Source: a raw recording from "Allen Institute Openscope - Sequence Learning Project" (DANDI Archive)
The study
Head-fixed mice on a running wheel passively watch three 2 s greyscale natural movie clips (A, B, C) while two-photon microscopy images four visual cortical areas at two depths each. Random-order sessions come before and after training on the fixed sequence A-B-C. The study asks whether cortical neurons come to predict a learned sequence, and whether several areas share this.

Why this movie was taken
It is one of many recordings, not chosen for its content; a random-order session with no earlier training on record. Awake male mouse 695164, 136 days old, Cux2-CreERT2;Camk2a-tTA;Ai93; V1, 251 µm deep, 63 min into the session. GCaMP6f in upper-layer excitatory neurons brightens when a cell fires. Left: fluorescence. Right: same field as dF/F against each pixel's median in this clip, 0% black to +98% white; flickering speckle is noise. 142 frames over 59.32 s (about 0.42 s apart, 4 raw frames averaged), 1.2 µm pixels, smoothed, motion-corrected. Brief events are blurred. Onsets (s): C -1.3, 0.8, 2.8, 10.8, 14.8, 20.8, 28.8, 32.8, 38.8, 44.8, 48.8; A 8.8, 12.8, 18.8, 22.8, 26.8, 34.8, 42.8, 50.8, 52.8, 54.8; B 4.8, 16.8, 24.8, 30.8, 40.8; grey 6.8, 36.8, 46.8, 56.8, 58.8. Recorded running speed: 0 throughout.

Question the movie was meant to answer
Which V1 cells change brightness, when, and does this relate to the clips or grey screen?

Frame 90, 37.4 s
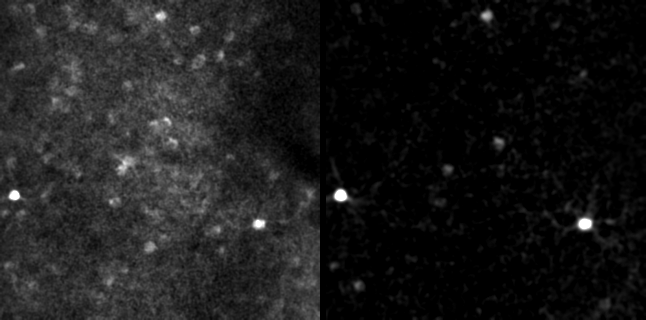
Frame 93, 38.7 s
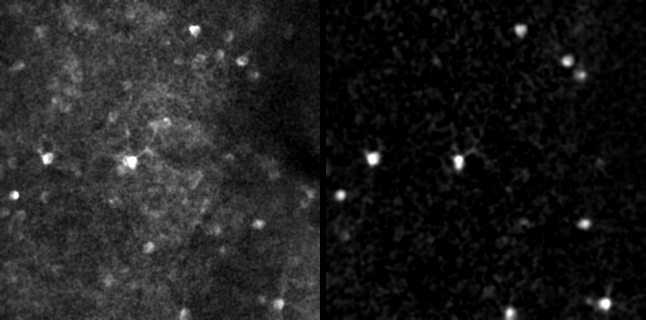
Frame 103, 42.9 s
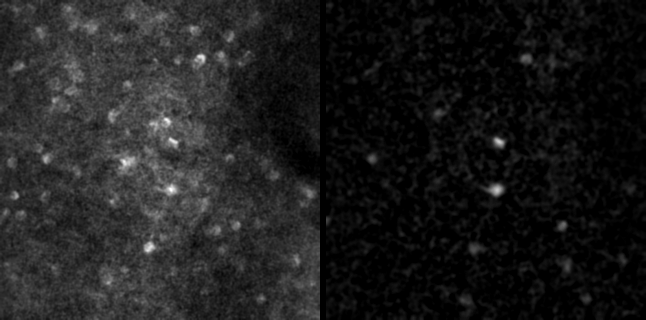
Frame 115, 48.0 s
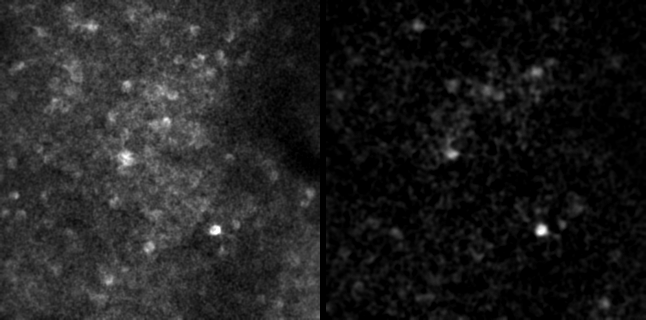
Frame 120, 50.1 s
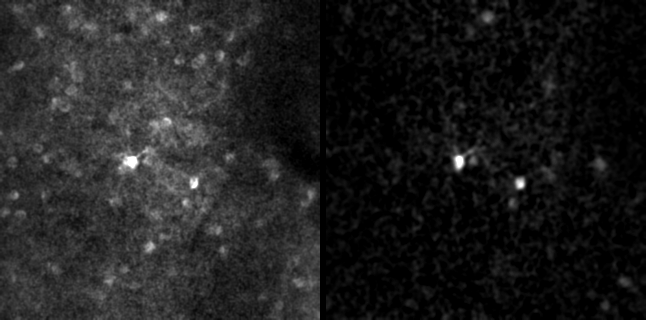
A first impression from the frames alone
The same six neurons are recruited in the two greys after clip A, but with different timing. The sheets at 38.7 s and 58.1 s share at least six soma positions. The greys after B and C do not show this group. Timing differs between the two events. The far-left and lower-right cells are already bright 0.2 s into the first of these greys (37.0 s) and saturated at 0.6 s, about 1 s before the others. At 57.2 s (0.4 s into grey) they are dark, and at 58.1 s they are only moderate beside the saturated group. Stable membership with unstable latency fits an internally recurring ensemble better than a fixed-latency offset response (inference). Several members also fire during clips: the central cell in C, and apparently the lower-right cell in B at 32.0 s. Only two events are available.

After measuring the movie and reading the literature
Same cells light up in two blank screens
In one minute of mouse visual cortex, the same six nerve cells lit up in two of four full blank-screen periods, more than chance predicts, but two of the six started almost a second later the second time; two events cannot show whether the screen change or the brain itself triggered them.

What cannot be tested here comes first. Whether the brain or the screen triggers the group needs full-session traces with pupil and eye position. The one available test of firing outside grey went against a free-running ensemble: at most three of the six cells co-activate in clips, as independent firing gives.

What is seen is solid. Upper-layer V1 cells in this resting mouse are nearly silent for 29 s, then about five times more active. Six cells spread from the top to the bottom of the field are all recruited in two of the four full greys, at 36.8 and 56.8 s, with 0.58 to 1.7 dF/F against noise of 0.04 to 0.08. The grey at 46.8 s, after C, recruits none. The grey at 6.8 s, after B, recruits the top cell only, but in the quiet epoch. Tissue movement is at most 0.3 px.

With cell rates and window counts fixed, the two greys share 5 to 8 cells against about 2 expected, in four versions of the test. An overlap this large in any non-adjacent pair of windows occurs in 6, 42, 52 or 130 of 4000 swaps, depending on threshold and ROI merging. Membership is therefore above chance, though weaker in the strictest version (p 0.033).

Timing differs, as the first reader said. In the first grey, lower-right and far-left cells rise at onset and the other four follow 0.8 to 1.5 s later. In the second, all six rise between 0.76 and 1.0 s. The delay of far-left and lower-right holds at every threshold tried, including half of peak; top and vessel keep their latency within one 0.42 s bin. Frame averaging blurs timing but cannot make a two-bin shift.

A strictly fixed latency is thus excluded for two of six cells. A looser visual response to the A-to-grey change is not: it occurs at 2 of 2 such changes here, while A followed by any clip recruits 0 or 1 of 6 in eight cases. Against it, the later session shows the group at 0 of 2 such changes, but only three of the six were still active, in a trained, running mouse.

In LM of another, running mouse, five other cells recur in greys with varying latency and without clip A, at low amplitude. Two further movies show no recurring groups.

Recurring ensembles on blank screens in mouse visual cortex are known, as is activity in grey gaps. This is a clear single example of a known kind; its trigger is open.

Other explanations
1. Visual response to the A-to-grey change or to grey, loosened by adaptation or eye position (about 40%). For: 2 of 2 A-to-grey changes recruit 6 of 6, while A-to-clip and A-to-A changes recruit 0-1 of 6 in all 8 cases (only 44.8, 52.8, 54.8 and arguably 28.8 s are in the active epoch); no excess in clips. Three A clips precede the second event, one the first, so adaptation differs. Against: 0 of 2 A-to-grey changes in the later session (running, training and lost cells confound); latency and order change. Grey alone is disfavoured by 0 of 6 at 46.8 s.

2. Shared arousal or rate change without specific membership (about 6%). For: activity rises about 5-fold at 28.7 s. Against: swaps hold window counts and cell rates fixed.

3. Chance plus selection of a striking pair (about 3%). For: strictest family-wise p 0.033. Against: the other three versions give 6, 42 and 52 of 4000. The link to A is not covered: among active-epoch greys that follow a clip, 2 of 2 after A and 0 of 1 after C.

4. Motion, focus or display artefact (about 1%). Against: shifts at most 0.3 px, dendrites visible.

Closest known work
Nearest: PMC8376248 (opened, passages), Perez-Ortega et al. 2021. Same: recurring L2/3 ensembles in awake mouse visual cortex on a blank blue screen and with gratings; less than half of neurons active across any two sessions. Differs: many events, gratings, static screen. Left as new: only this instance, six cells in two greys after a movie clip with changed order; the passages I read do not report that, but I did not read the whole paper. It cites Miller et al. 2014 (stimuli recruit intrinsic ensembles), which I did not open.

PMC10849505 (opened, passages): V1 L2/3 sequence learning with temporally specific activity in the grey inter-sequence period. Differs: averaged over trials, grating sequences.

PMC11015011 (opened, passages): ensembles with inactivated members, compared across spontaneous and interstimulus periods. Differs: no grey-recurring group in the passages read.

PMC8397750 (opened, passages): sparse episodic V1 movie responses with variable gain; grey only as a gap. PMC9197391 (search abstract only).

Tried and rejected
Same group at A-to-grey in the later session: field matched at r 0.71, but top, central and lower-right were silent in both greys; the other three never exceeded 0.16 dF/F, so are uninformative. The 40.0 s re-firing of top, vessel and central in clip C: three of six is the chance expectation. General A-to-grey similarity: r 0.41 here, 0.30 in the later V1 session, -0.06 in LM of the same mouse, one pair each, not enough. The same swap test in the other movies: repeats found in 588 (C clips, p 0.015) and 5690 (greys, p 0.0017), borderline in 530 (p 0.055), none in 4615 (p 0.50) and 4788 (p 0.56), so recurrent groups are not seen everywhere. The LM grey group is small (0.23-0.51 dF/F) and clustered in a running mouse; shared neuropil or motion is not excluded.

